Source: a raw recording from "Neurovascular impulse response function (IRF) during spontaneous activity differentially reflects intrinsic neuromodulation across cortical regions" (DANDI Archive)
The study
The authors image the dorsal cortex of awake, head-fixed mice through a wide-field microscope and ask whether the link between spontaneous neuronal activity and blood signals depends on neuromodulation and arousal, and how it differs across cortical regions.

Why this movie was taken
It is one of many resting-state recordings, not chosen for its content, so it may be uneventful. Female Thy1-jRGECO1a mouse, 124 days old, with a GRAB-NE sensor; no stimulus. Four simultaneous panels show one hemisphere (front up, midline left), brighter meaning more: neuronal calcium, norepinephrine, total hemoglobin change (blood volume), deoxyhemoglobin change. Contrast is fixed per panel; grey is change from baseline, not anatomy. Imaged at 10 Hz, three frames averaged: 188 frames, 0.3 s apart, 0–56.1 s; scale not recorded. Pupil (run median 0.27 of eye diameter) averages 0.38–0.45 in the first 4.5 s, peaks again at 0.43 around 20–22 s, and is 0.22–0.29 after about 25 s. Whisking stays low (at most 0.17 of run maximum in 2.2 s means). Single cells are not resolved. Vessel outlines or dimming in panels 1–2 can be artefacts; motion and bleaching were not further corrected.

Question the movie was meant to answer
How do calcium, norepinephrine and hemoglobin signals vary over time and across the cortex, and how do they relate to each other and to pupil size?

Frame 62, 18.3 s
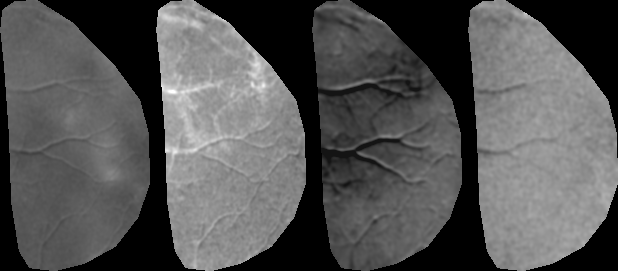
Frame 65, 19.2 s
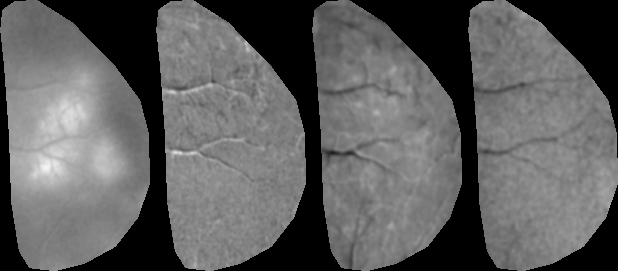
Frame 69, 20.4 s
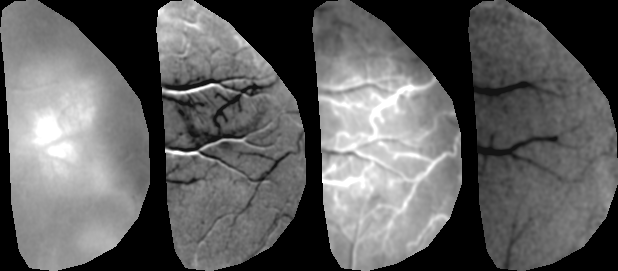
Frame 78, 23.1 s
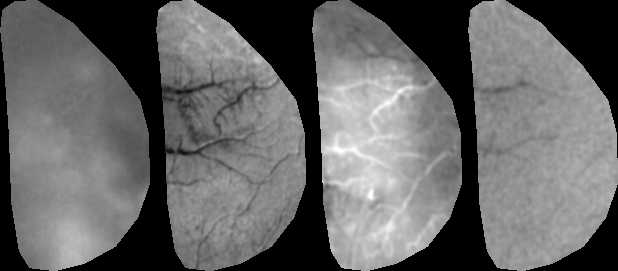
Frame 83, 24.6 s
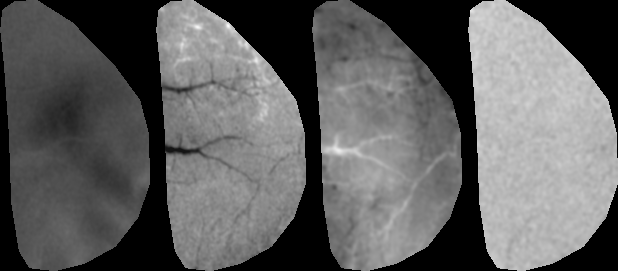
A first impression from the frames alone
Draining veins suddenly lose blood as calcium rises across the hemisphere, before arteries fill. Seen: at 18.3, 31.8, 38.4 and 46.2-46.5 s total hemoglobin drops in the midline trunks within about a frame of a broad calcium rise. Arterial filling above baseline follows later, clearly after 18.3 and 38.4 s. The notes found the loss across the full vessel width, which sideways displacement alone would not give. Established: draining veins lose blood at locomotion onset in other mice (PMC11931294). Here whisking is low, so much smaller movements or breaths may be enough (inference). Loss of absorption could also inflate the calcium rise itself.

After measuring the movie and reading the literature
Midline brain veins lose blood as cortex activates
In one minute of recording from one quiet mouse, the large veins draining the top of the brain lost blood within about a third of a second of four of seven sudden, hemisphere-wide bursts of nerve-cell activity, before blood in the arteries had risen above its starting level.

Large midline veins drain dorsal cortex into the sagittal sinus. They are thin-walled, so pressure in the skull or chest can change their volume quickly (established knowledge). What triggers their emptying here could not be tested: no body video, breathing or pressure trace, and no raw reflectance for motion registration.

Seen: veins lost blood at 4 of 7 broad calcium rises in this clip. On average, trunk hemoglobin fell 1.9 uM in the same 0.3 s frame in which calcium rose 2.3 %; the artery was above its start by the second frame and at +2.0 uM by the third. Vessel shift or blur should leave a profile whose summed change is at most about 1 times its centre; loss gives about 6. Three of three cleaner events gave 4.4-6.8 in both trunks. The event at 18.3 s is mixed with movement, a wider tissue fall and clipped pixels.

Against a simple story: three of seven calcium rises had no venous loss, and two of seven venous drops had no calcium rise. Arteries start to gain over nearby tissue in the first frame, so only filling above baseline is later. The veins' return is partly the surrounding tissue filling; relative to it they stayed low for over 2 s after two of four events. Movement terms explain 63 % of the core signal, and one full-width drop (21.0 s) came with motion and no calcium rise. One of five other movies shows a weak repeat (p=0.018); four do not, and in the only other clip of this mouse the sign was reversed in two of two rises.

Could processing produce it? Averaging three frames turns motion into blur, which the profile test separates from loss; display clipping would hide loss, not create it. But averaging prevents any ordering of calcium and vein within 0.3 s, and this is a 56 s excerpt of a 900 s run chosen from the half with most pupil change, so the rate cannot be generalised. The hemoglobin calculation from raw reflectance was not rechecked.

The most likely account, inferred, is a small movement or breath that arouses the cortex and empties the veins. The calcium rise is not explained mainly by lost absorption: tissue hemoglobin changed by less than 1 uM at onset, and larger falls elsewhere brought little calcium.

Eyre and colleagues (PMC11931294) already showed this fast venous fall at locomotion onset, of a size independent of running, without neural recording. What is left as new is simultaneous calcium with low whisking, from a handful of events in one mouse. The dataset's abstract does not mention it; its paper was not found. A real effect, but a new case of a known kind.

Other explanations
1) Motion, defocus or other optical change alone: about 0.15. Against: phantom ratios; of 24 displacement swings of comparable size without a calcium rise, only 1 (21.0 s) had an integral fall beyond -3. For: motion is present at every event; 21.0 s shows a -5.4 fall with motion and no calcium rise; 49.2-49.5 s shows gains of +5.8 to +6.6 with motion; tilt, illumination and non-rigid change are untested.
2) Deep breath as the specific trigger (a subset of the best explanation): about 0.15. Global deoxyhemoglobin falls 1.3-2.5 uM in the event frame, earlier than the 0.8-1.2 s lag in 16124003. Against: not consistent across movies; breathing not recorded.
3) Active venous constriction driven by neurons: about 0.05; 3 of 7 rises lack it.
4) Coincidence of independent events: about 0.1, given few events and non-replication in 4 of 5 movies.
5) Calcium rise made by lost absorption: about 0.05. Tissue HbT changed -0.8 to +0.1 uM while calcium rose 1.9-2.8 %; HbT falls of 1.5-1.8 uM at 5.1, 34.5 and 48.0 s came with calcium changes of -1.0 to +0.5 %. At 1.5 and 52.2 s both moved (HbT -1.5, calcium +2.5 %), so a contribution is not excluded. Recomputing calcium from raw data could not be done.
6) Indicator crosstalk into reflectance: under 0.05; not expected to select vein trunks (inference).

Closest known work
PMC11931294 (opened) is nearest: 2343 locomotion events; total hemoglobin in large midline draining veins falls fast at onset, before the artery peak, with size independent of running. Same: vessel, sign, speed, order. Differs: running mice aged 9-12 months including disease models; no neural recording (a stated limitation). New here: simultaneous neuronal calcium, low recorded whisking, at 4 of 7 rises in one clip.
PMC8802326 (opened): small movements raise intracranial pressure and drive hemodynamics; no fast draining-vein loss in passages read.
PMC6893036 (opened, passages): respiration and oxygenation in locomotion; PMC11931294 says one of its images shows a similar vein.
PMC10592480 (opened, passages): same kind of mouse, calcium plus HbT; no venous loss in passages read; hemodynamics low-passed at 0.25 Hz.
PMC4181491 (abstract only): dural vessels constrict in locomotion.
PMC9191662 (opened, passages): fast imaging in awake mice; no sharp vein constrictions in passages read.

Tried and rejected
Global HbT as the readout: its largest drops mostly do not match calcium rises. Venous loss as a general follower of calcium: fails in 3 of 7 rises here and is not significant or is reversed in 4 of 5 other movies. Fast venous refilling: holds for absolute HbT on average, but not relative to flank after 18.3 and 46.3 s. Whole-field vein masks were contaminated by a lateral shadow, so medial trunks were re-tested. A fast deoxyhemoglobin drop as a general marker: not consistent across movies. 18.3 s as a clean event: motion and clipping.

